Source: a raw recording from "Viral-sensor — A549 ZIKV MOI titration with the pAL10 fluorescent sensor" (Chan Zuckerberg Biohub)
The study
Live A549 human lung adenocarcinoma cells carrying a fluorescent Zika-virus sensor were imaged in 3D over time on a Dragonfly confocal, in one uninfected well and wells infected at MOI 0.2, 1 and 5 (16 fields each), as part of a viral-sensor timelapse effort.

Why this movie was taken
It is one field of the uninfected control, the baseline for the infected wells; no virus was added. Left: sensor fluorescence (white). Right: label-free reconstructed phase of the same field, one plane. From general knowledge, not the record, such sensors are anchored in the endoplasmic reticulum and move into the nucleus once viral protease cuts them. 100 frames, 30 min apart, 0 to 49.5 h after the first frame; time since infection in the experiment is not recorded. 0.412 µm per pixel. Fluorescence is a projection that may not span the cells' whole depth, shown at fixed contrast with gamma 0.7; bright parts can saturate. Bleaching, drift and focus are uncorrected. Fields of one well may overlap. The field was not chosen for its content and may be uneventful.

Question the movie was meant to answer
Without virus, where is the sensor signal in the cells, and do its distribution or brightness, or the cells' shape and number, change over about two days?

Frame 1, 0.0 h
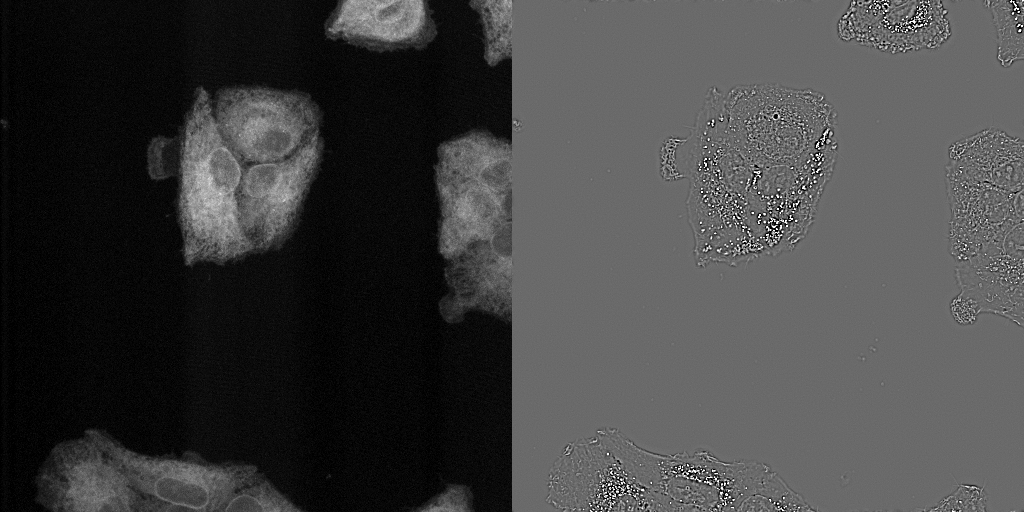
These A549 cells, an epithelial line from a lung adenocarcinoma, carry a Zika sensor that reports protease activity by where it sits. Sensors of this type are generally tethered in the membrane of the endoplasmic reticulum (ER), where Zika replicates and its NS2B-NS3 protease works; cutting the tether frees the fluorescent part to enter the nucleus. With no virus here, the sensor should stay put, and the movie tests whether growth, division, stress or stray cleavage by the cells' own enzymes can shift it.

At the start the sensor looks uncut. It fills the cytoplasm as a fine mesh, thins toward the cell margins and rings several nuclei, as expected for ER continuous with the nuclear envelope. Nuclear interiors are dimmer than the surrounding cytoplasm; their remaining haze could come from ER above and below in the projection, or from a little free sensor. Neighbouring cells differ in brightness, probably through unequal expression or thickness.

The cells are spread and attached in small islands, including a central group with three clear nuclei, and have ample bare substrate to grow or migrate into. Phase shows many dense granules in the cytoplasm, probably lipid droplets or lysosome-related vesicles, and no obviously rounded mitotic or dying cells.

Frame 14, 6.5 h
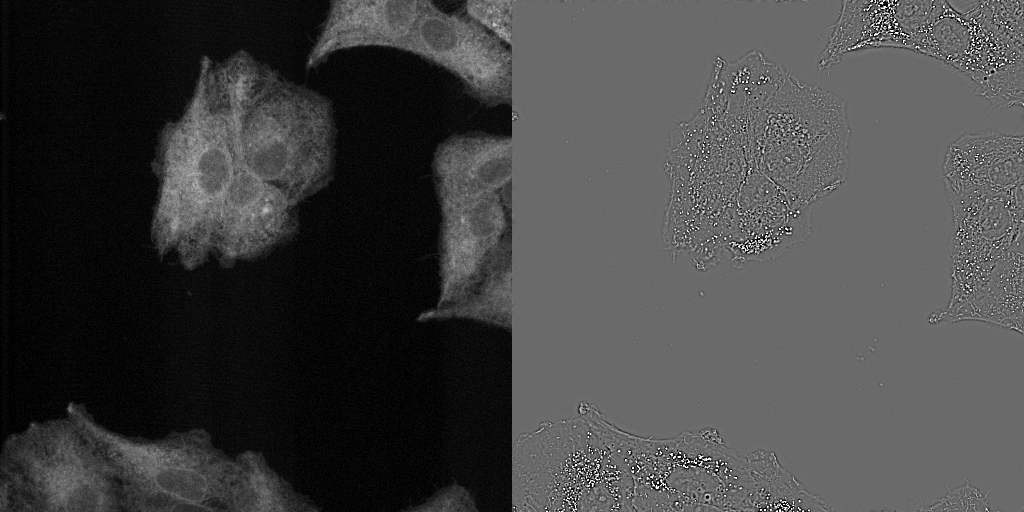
The cells are crawling and exchanging places while the sensor stays on the ER: all three nuclei in the central island remain darker than their cytoplasm. Without virus, motility alone has not driven visible nuclear entry. The rims look less bright than at the start and the cytoplasm has dimmed, probably from spreading, focus or bleaching rather than cleavage, since no nucleus brightens.

The island keeps its three cells in contact but changes arrangement. Until 3 h the lower right cell stretched an arm around the outer side of the rounder upper cell; by 4.5 h it had withdrawn the arm, carrying its granules back, and the rounder cell spread into that side. On the inner side, processes now reach upward: the left cell holds a long extension, and a thin strand that seems to come from the lower right cell squeezes between its two neighbours. Such switching probably reflects actin-driven protrusion, contraction and shifting adhesions. A few bright spots beside the lower right nucleus from 5.5 h may be compacted ER or lysosomes.

Cells at the upper right advance into the field with a smooth concave edge, suggesting tension between anchored corners. No division or death is evident.

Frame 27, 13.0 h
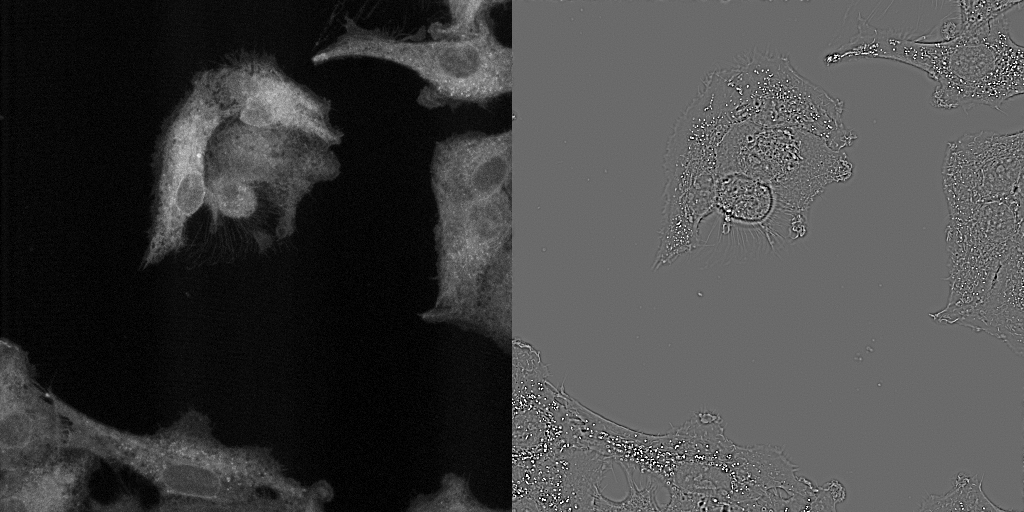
The island's left-hand cell divides, giving a stringent test of the uncut sensor. It is flat with one nucleus at 6.5 h; at 7 h it has rounded on long retraction fibres, with bright membrane around a dark central patch, probably chromosomes excluding ER. By 7.5 h it is two compact cells, and both have rimmed nuclei by 8.5 h. Human cells break down the nuclear envelope in mitosis and rebuild it from ER, so the sensor probably rejoined those membranes. Both daughter nuclei are again darker than their cytoplasm, so division leaves no lasting nuclear signal. The daughters look brighter probably because their ER is packed into less spread cells.

The upper daughter then crawls around the rounder cell's top edge, while its sister stretches along the left side. The lower right cell again wraps an arm around the rounder cell from about 10 h, then abruptly enters mitosis: at 12.5 h it has rounded up, leaving a fringe of retraction fibres, and holds a dark patch like the first cell's. At 13 h it is a small round body with a strong phase rim.

Elsewhere, cells stretch into tapered tails and concave edges as they migrate.

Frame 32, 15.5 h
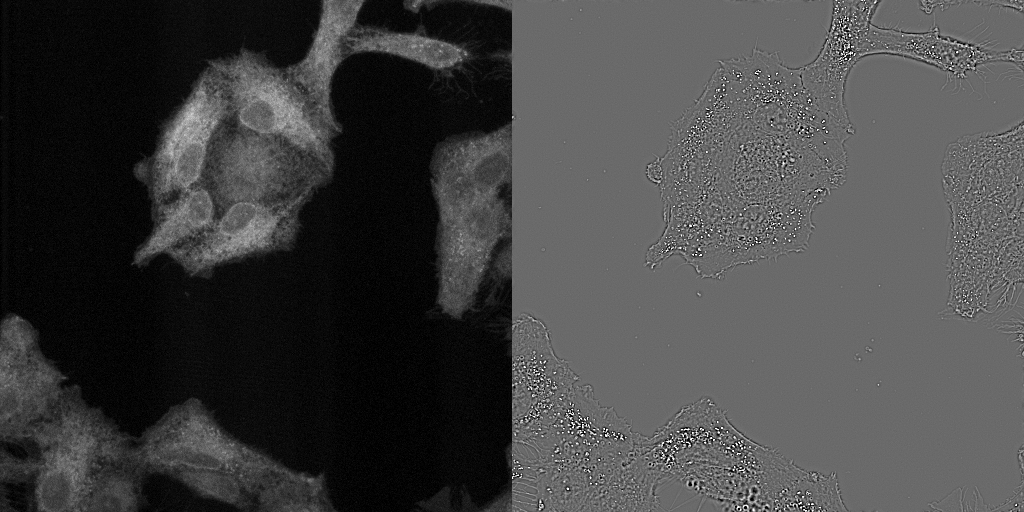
The lower right cell has completed mitosis, ruling out early death as the reason it rounded. By 13.5-14 h two compact cells sit apart where it rounded, and they flatten along the island's lower edge, raising its count to five. At first sensor fills the right daughter with no clear dark nucleus, probably because its ER is still packed around re-forming chromatin; by 14.5-15 h both daughters show rimmed nuclei darker than their cytoplasm. This second division again leaves no lasting nuclear signal. The dim central cell's nucleus is hard to distinguish at 15.5 h, more likely from overlying ER than cleavage.

A cell from above plants an extension on the island by 14.5 h and widens that contact. Beside it, the long-tailed migrating cell probably divides. It is flat with a clear nucleus at 14 h; at 14.5 h it has shrunk to a thin strand and a compact body with radiating fibres, and a dark central patch replaces the nucleus, as in the island's mitoses. By 15.5 h an elongated cell lies where the strand was, perhaps one daughter, though the field edge hides the rest. The right-hand cell pulls in its pointed corner around 15 h, probably after an adhesion releases.

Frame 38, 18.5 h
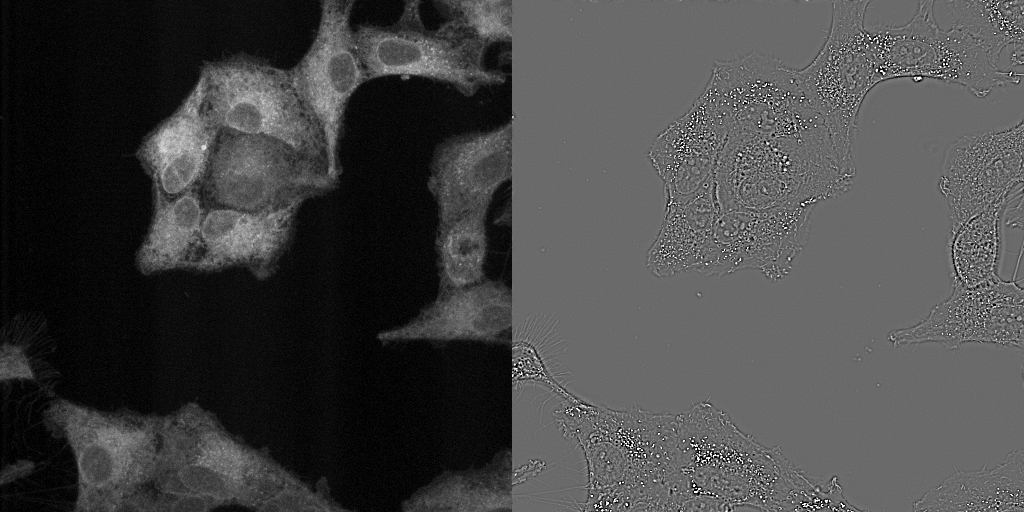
Another cell appears to enter mitosis, while interphase cells mostly keep the sensor on the ER. The right-hand cell is flat with a faint nucleus at 18 h; half an hour later it is narrow and strongly rimmed in phase, and its smooth nuclear outline has given way to an irregular dark patch within bright cytoplasm. These are probably condensed chromosomes excluding ER membrane, putting it near prometaphase, though a stage cannot be fixed without a DNA marker.

The lower-left cell also pulls in between 17.5 and 18.5 h, leaving a tether and many retraction fibres; this could be mitotic rounding or migration.

Within the island, the two lower daughters spread and keep dark, rimmed nuclei. The central cell pushes a lobe out between its neighbours to the free edge by 18 h. Its nucleus is visible again but about as bright as its thin cytoplasm, so overlying ER or a little free sensor remain possible. The two upper-right cells show clear, dark nuclei, consistent with, but not proving, the suspected division there.

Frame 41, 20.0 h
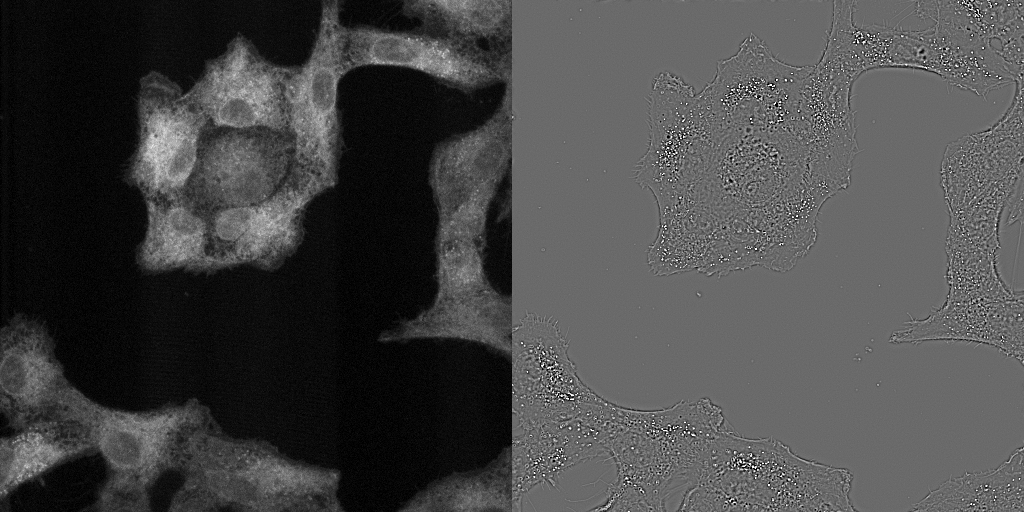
The cells are re-spreading and closing ranks, and the sensor stays largely on the ER. The right-hand cell has probably just divided. At 19 h its strong phase rim and dark central patch are gone, and a deep cleft crossed by fine fibres parts its territory into two bodies, the lower one compact and without a clear nucleus. The cleft closes by 19.5 h as both flatten, and the upper body then merges to view with the neighbour overlying it.

At lower left, the pulled-in cell's territory is refilled by 19.5 h, when a nucleated cell spreads over the area marked by retraction fibres while another elongates below it. These may be daughters, though migration from outside the field is possible. The adjoining cell reaches toward them at 19 h and joins them along a smooth concave edge.

In the island, the left cell narrows at 19 h, then pushes outward and forms a ruffled lobe by 20 h. The migrant from above broadens down the opposite side and meets the lower right daughter, so the central cell loses its free edge. That daughter's nucleus is now only slightly dimmer than its cytoplasm, more likely overlying ER than cleavage.

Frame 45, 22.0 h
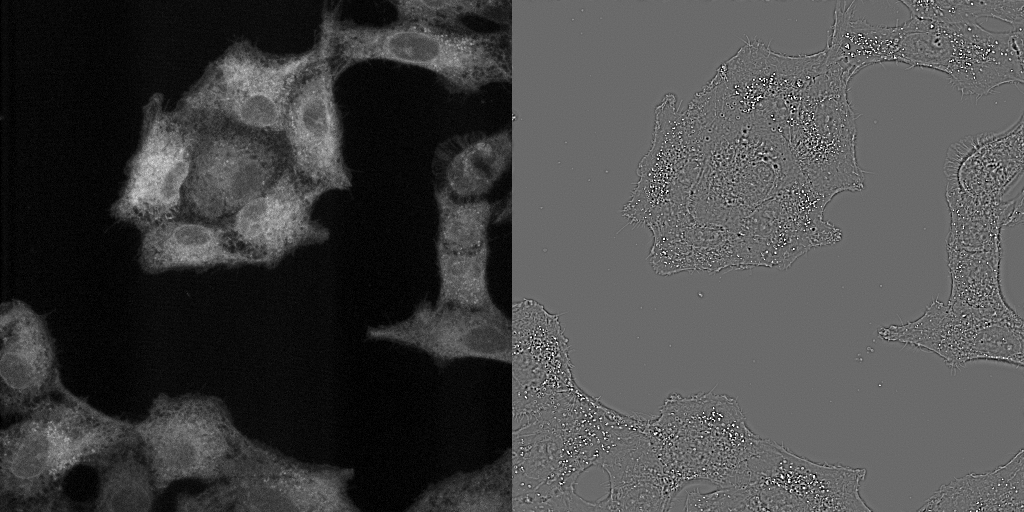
Another cell is probably entering mitosis, while the cells around it keep migrating with the sensor on the ER. The upper cell of the right-hand column is flat with a faint nucleus at 21.5 h. By 22 h it has pulled in, left radiating fibres and gained a strong phase rim, and irregular dark patches replace its nuclear outline, probably chromosomes excluding ER. Below it, a boundary re-forms from 20.5-21 h where the cleft stood at 19 h; by 22 h it separates two compact, equally bright cells, probably the daughters of that earlier division.

In the lower group, one cell crawls toward the open substrate, its nucleus advancing steadily while the arc behind it thins to a strand by 22 h, as if its rear were being pulled in.

In the island, the left cell's process along its lower neighbour is gone by 22 h, after it briefly pushes out a lobe at 21.5 h. The migrant's tail thins as its body settles in. The lower right daughter's nucleus shows a sharp rim and dimmer interior at 20.5-21.5 h, supporting overlying ER over cleavage.

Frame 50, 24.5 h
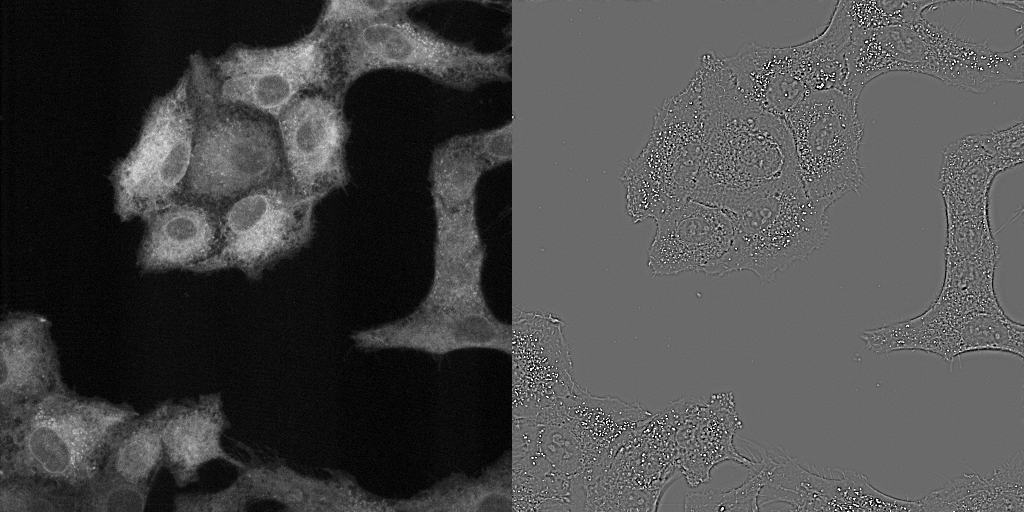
Another division finishes in the lower group, again without clearly dark daughter nuclei at first. The cell at its free edge is flat at 22 h; by 22.5 h it has contracted, leaving retraction fibres, and irregular dark patches fill its middle, probably chromosomes excluding ER. At 23 h a narrow bridge joins two compact halves, so cytokinesis is well under way, and by 24-24.5 h both daughters have re-spread side by side. The left one has a faint rimmed nucleus, while the right one's is hard to distinguish, probably because packed ER still overlies it. If this was the crawling cell, the thinning strand at 22 h may partly have been premitotic retraction.

The cell that rounded in the right-hand column has flattened by 22.5 h. It has probably divided, with one daughter toward the field edge.

In the island, the central cell regains a free edge by pushing a dim lobe between its left and upper neighbours from 23 h. The upper cell broadens its contact with the upper-right cells. The bright island cells keep dark, rimmed nuclei.

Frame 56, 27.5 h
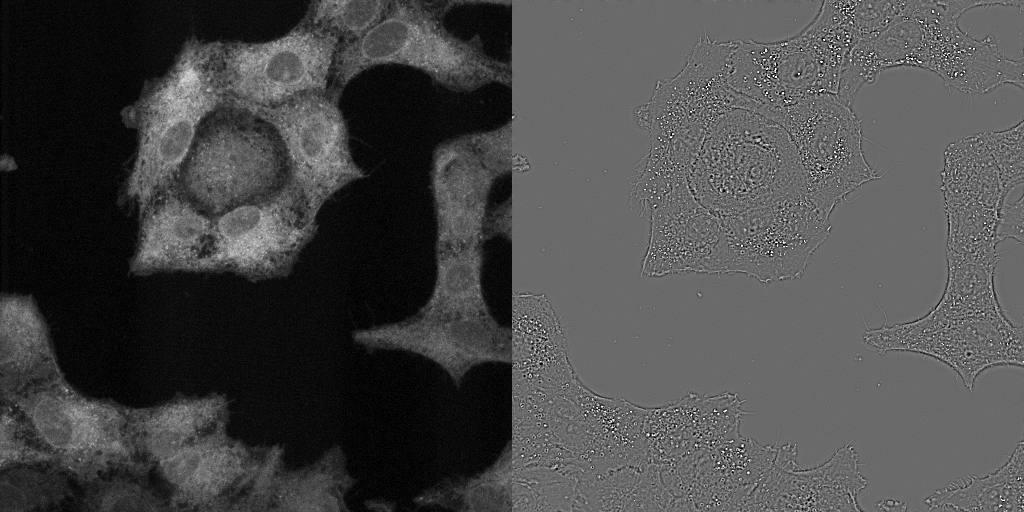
The island is sealing around its central cell while the sensor stays on the ER. The left and upper cells spread toward each other, squeezing the central cell's lobe from a broad tongue at 24.5 h to a remnant by 26.5 h; by 27 h it is gone, and the central cell is a disc enclosed by five neighbours. Its ER gathers inward, leaving a dim peripheral zone, probably thin lamella or overlap with neighbours. Its nucleus is dimmer than the surrounding cytoplasm at 25-26.5 h but indistinct at 27.5 h without brightening, which favours overlying ER over cleavage. The lower left daughter's nucleus also becomes blurred and patchy as it spreads; it stays flat, so mitosis is not evident.

In the lower group, both new daughters show rimmed nuclei by 26 h, about three hours after they separated, supporting packed ER as the earlier mask. The strip of cells beside them separates between 25.5 and 26 h, leaving retraction fibres, and another cell is already spreading a ruffled lobe into the gap at 26 h.

The right-hand column extends a lobe downward at 25 h, withdraws it, then tries again at 26.5 h, leaving a pointed, probably anchored corner.

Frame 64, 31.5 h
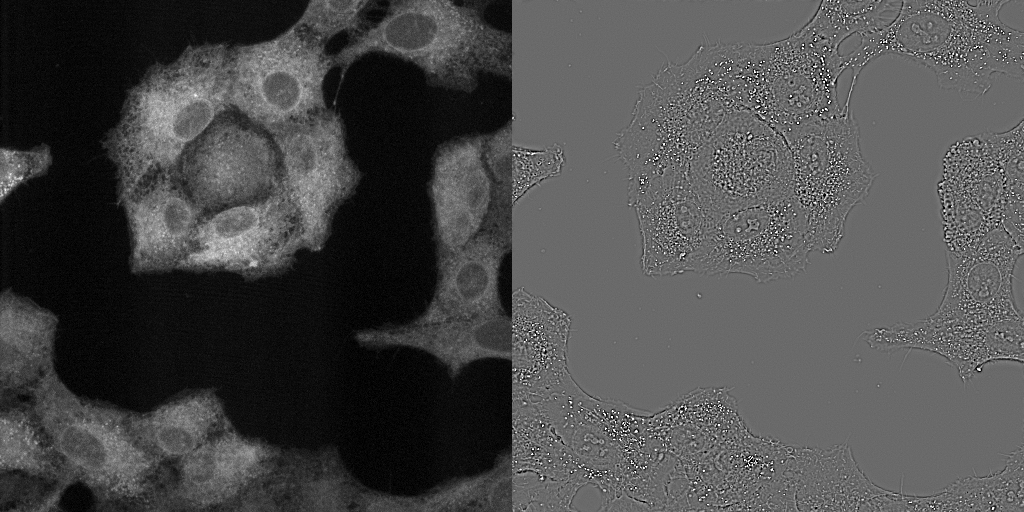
The cells are mainly rearranging their contacts, and the sensor stays on the ER with no new division evident. The lower left daughter's nucleus, blurred at 27.5 h, is a rimmed oval darker than its cytoplasm from 29 h, which supports the earlier blur being overlying ER rather than cleavage or mitosis.

In the island, the migrant on the right advances down the lower right daughter's outer side: a narrow strip lies there at 29.5 h and a broad, blunt lobe by 31 h. Its own nucleus grows harder to see without brightening, probably because ER overlies it. The left cell also spreads toward open substrate, while the central cell stays enclosed, its nucleus still indistinct.

The upper-right cells pull away from the island: gaps open from 28 h, leaving thin tethers, probably at surviving adhesions. Conversely, the lower group has joined its right-hand neighbour by 29 h through a thin sheet with a smooth concave edge. In the right-hand column, the upper cell narrows and its granules crowd its border, while a lower nucleus becomes clearly dark and rimmed.

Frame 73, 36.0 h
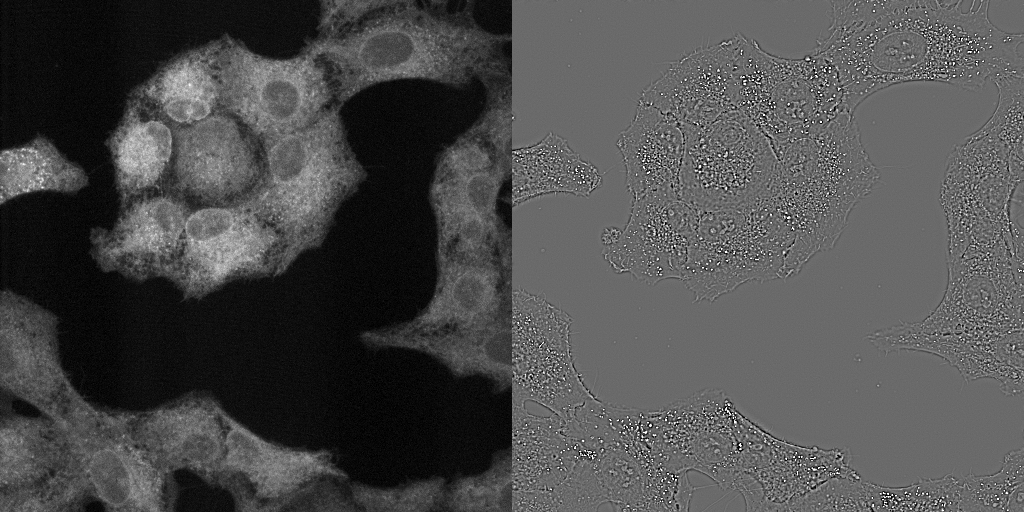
The island's left cell divides, and its daughters quickly restore the sensor's ER pattern. It is flat with a rimmed nucleus at 33.5 h; by 34 h it has rounded, left long retraction fibres and surrounded a dark central patch with bright membrane, probably chromosomes excluding ER. Two compact daughters flank the central cell by 34.5 h, and by 35 h both show rimmed nuclei dimmer than their cytoplasm. This cell can be followed back to the lower daughter of the first division, so its cycle took about 27 h and long imaging has not stopped proliferation.

The migrant's nucleus, obscured at 31.5 h, is again dark and rimmed, supporting overlying ER. The central nucleus remains indistinct. The lower left daughter pushes a lobe outward by 36 h, and the upper-right cells rebuild broad contact with the island.

At the left edge, a speckled cell withdraws almost out of view at 33 h, leaving fibres and a strong phase rim, then pushes out a lobe from 33.5 h; mitosis is possible but mostly hidden. The right-hand column's upper cell spreads, revealing clearer nuclei.

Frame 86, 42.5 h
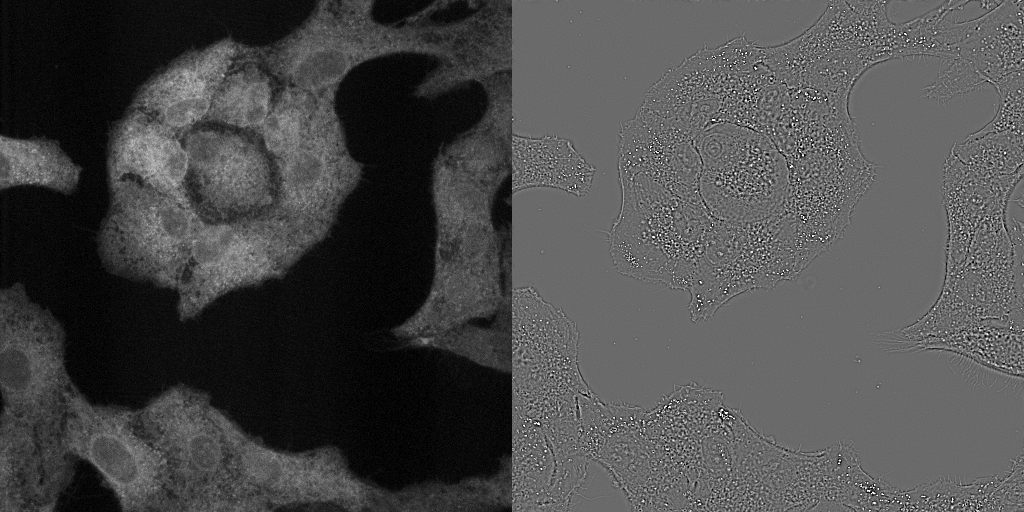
The island's upper cell divides, and the sensor again returns to the ER and nuclear envelope. This cell is flat with a rimmed nucleus at 39.5 h; at 40 h it has rounded beside the central cell with a dark patch inside bright cytoplasm, and by 40.5 h two compact daughters lie along the central cell's upper border. It therefore went from an intact nucleus to two cells in about an hour. Followed back, it is the upper daughter of the first division, so its cycle took about 33 h against 27 h for its sister. Both new nuclei are rimmed by 41.5 h, then blur as the daughters spread by 42.5 h, without brightening, which argues against cleavage. The island now holds eight cells.

The central cell's long-hidden nucleus emerges from 40.5 h as an off-centre, slightly dimmer disc, matching a round outline with a nucleolus in phase. This supports overlying ER as the mask. Its neighbours dim as they flatten, probably through thinning, perhaps with some bleaching.

The lower left daughter has absorbed its lobe by 37 h, while the lower right one extends a pointed process from 41.5 h. The lowest cell of the right-hand column pulls in by 42.5 h, leaving retraction fibres and a strong phase rim; this could be early mitotic rounding or migration.

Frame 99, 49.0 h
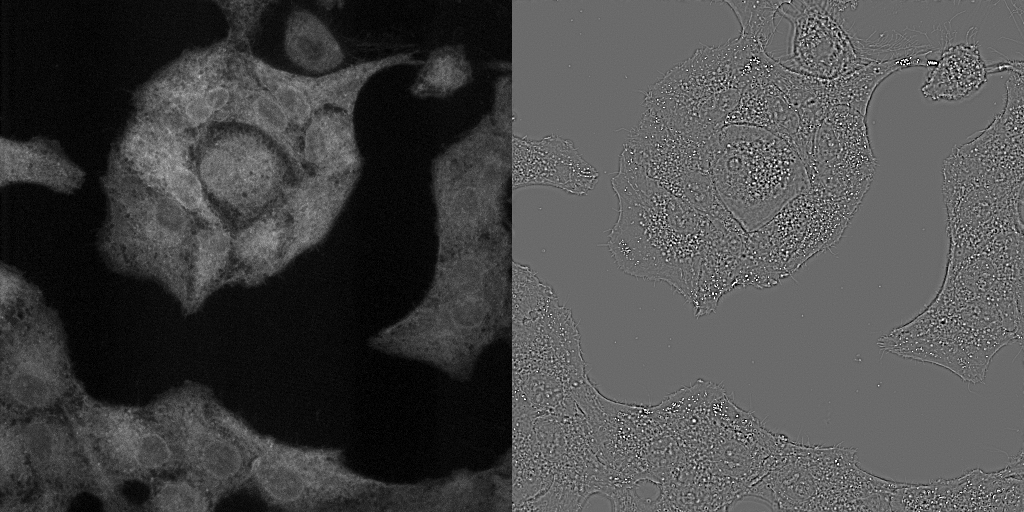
Divisions at the island's rim raise its count from eight to ten, and the sensor still returns to the ER. The migrant is flat at 42.5 h; at 43 h it has rounded on fine retraction fibres with a dark centre; by 44 h two compact cells replace it, with a clear boundary by 44.5 h and at least one rimmed nucleus by 46-47 h. The lower right daughter rounds at 47.5 h and is two cells by 48 h, about 34 h after its birth. Its daughters show faint nuclear rims at 48.5 h and re-spread by 49 h, when the outlines blur, perhaps under packed ER.

The lower group divides too. One of its cells is flat with a rimmed nucleus at 47 h; at 47.5 h it has shrunk, leaving a bright strand and a dark patch in bright cytoplasm, and compact cells, one with a rimmed nucleus, take its place by 48-48.5 h. At far lower left, a cell contracts at 46 h around a dark patch, and two nucleated cells refill its territory by 47-47.5 h, suggesting another division.

The central cell stays undivided and bulges toward the new pair's junction. It may have a long or arrested cycle; its nucleus again becomes hard to distinguish.

The upper-right cells contract sharply. One rounds with a strong phase rim at 48 h and is then a small granular body on a strand; the other is compact by 49 h with a clear, dark nucleus. Mitotic rounding, retraction or early death are possible. The right-hand column's lowest cell re-spreads by 44.5 h without a clear daughter pair.

